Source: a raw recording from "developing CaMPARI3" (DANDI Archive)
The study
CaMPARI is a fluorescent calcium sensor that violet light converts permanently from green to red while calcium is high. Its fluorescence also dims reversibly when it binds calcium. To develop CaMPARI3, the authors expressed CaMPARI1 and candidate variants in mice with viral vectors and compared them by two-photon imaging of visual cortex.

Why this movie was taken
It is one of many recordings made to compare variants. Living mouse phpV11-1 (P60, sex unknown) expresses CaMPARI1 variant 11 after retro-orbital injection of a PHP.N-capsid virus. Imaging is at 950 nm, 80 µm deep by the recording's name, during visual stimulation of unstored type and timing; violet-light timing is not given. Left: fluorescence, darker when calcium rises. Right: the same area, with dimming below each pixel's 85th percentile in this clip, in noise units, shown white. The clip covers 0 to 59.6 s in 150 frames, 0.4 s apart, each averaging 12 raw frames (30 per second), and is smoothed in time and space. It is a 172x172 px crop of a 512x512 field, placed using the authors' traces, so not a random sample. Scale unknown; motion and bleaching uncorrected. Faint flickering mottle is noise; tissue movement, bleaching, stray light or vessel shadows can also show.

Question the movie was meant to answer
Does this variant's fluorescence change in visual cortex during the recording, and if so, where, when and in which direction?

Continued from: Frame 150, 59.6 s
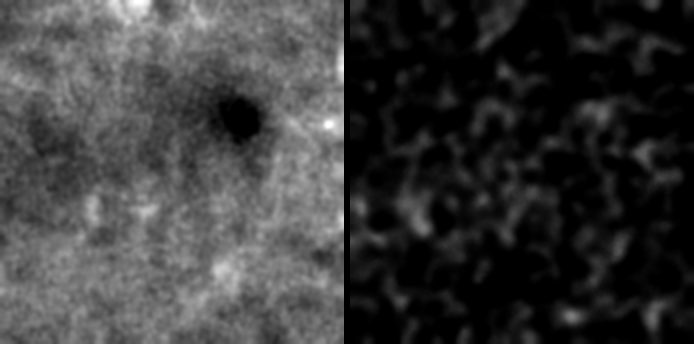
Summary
In visual cortex, spikes and synaptic drive let calcium into neurons, and pumps and internal stores then remove it. CaMPARI1 variant 11 dims while it holds calcium and brightens on release, so activity should appear as darkening that recovers. The field is probably layer 1 neuropil, a dense mix of dendrites and axons around what is likely a penetrating vessel, with a few cell bodies that show as bright rings around dark nuclei.

The tissue began near rest. Fluorescence fell about 2% across the whole field at about 12.8 s and mostly came back within 2 s. From 18.4 s one small ring-shaped cell below and to the left of the vessel dimmed sharply; it was darkest at 19.2 to 19.6 s, kept about two thirds of its dimming at 20.4 s, and was at rest by 22.0 s. This was probably a calcium transient in one cell body.

Weak shared dimming returned near 27, 36 and 38 s, and in changing patterns through much of 42 to 59.6 s. The cells held their positions and the tissue stayed equally sharp, so movement is not shown; shared activity, light level and slow bleaching remain possible. No second strong local response appeared.

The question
The movie answers this partly. Variant 11's fluorescence does change: one small cell below and to the left of the vessel became darker, the direction expected for rising calcium, from 18.4 to about 21.5 s, and then recovered. Its bright rim lost about 16% of its measured fluorescence and the opposite rim about 9%. Frame 19.6 s shows it best, against near-noise at that site at 0.0 s and no comparable signal at 36.0 or 50.0 s. The broad dimming, as at 36.0 and 59.6 s, cannot be separated from changes in collected light, bleaching or noise. Without stimulus times, the transient cannot be tied to vision, although CaMPARI1 does dim during visual stimuli in some neurons of mouse visual cortex (PMC9871923). The field lost about 1.5% of its green between the first 11 s and the last 38 s, which slow bleaching could explain; the active cell regained its brightness after its event, so photoconversion is not suggested, but there is no red channel here. One crop, chosen from the authors' traces, cannot rank this variant.

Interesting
1. The active site had a core and a lobe on opposite sides of a dark centre. They dimmed and recovered over nearly the same frames, as the cytoplasm around one nucleus would; a ring-shaped cell in another mouse with this variant, at the same depth, dims in the same way. I am fairly confident that it is one cell body, less so of its type. A depth stack with sparse labelling would test this.

2. The cell responded strongly once and then stayed quiet for about 38 s, apart from a faint dip near 48 s that is no larger than noise elsewhere. It could be a rarely firing neuron, a selective visual response, or a sensor that misses smaller events. The lack of a strong repeat is clear; the reason is unknown. Repeated, timed stimuli with a second calcium sensor or electrical recording would separate these.

3. Weak field-wide dimming came in spells, about 19 to 28 s, 46 to 52 s and after 56 s, on a slow overall decline. Changes in arousal could raise shared activity, but the sensor-poor vessel gap tended to dim along with the tissue, which favours light level, and my confidence in a neural cause is low. Tracking pupil size and running, with a calcium-insensitive reference protein, would test it.

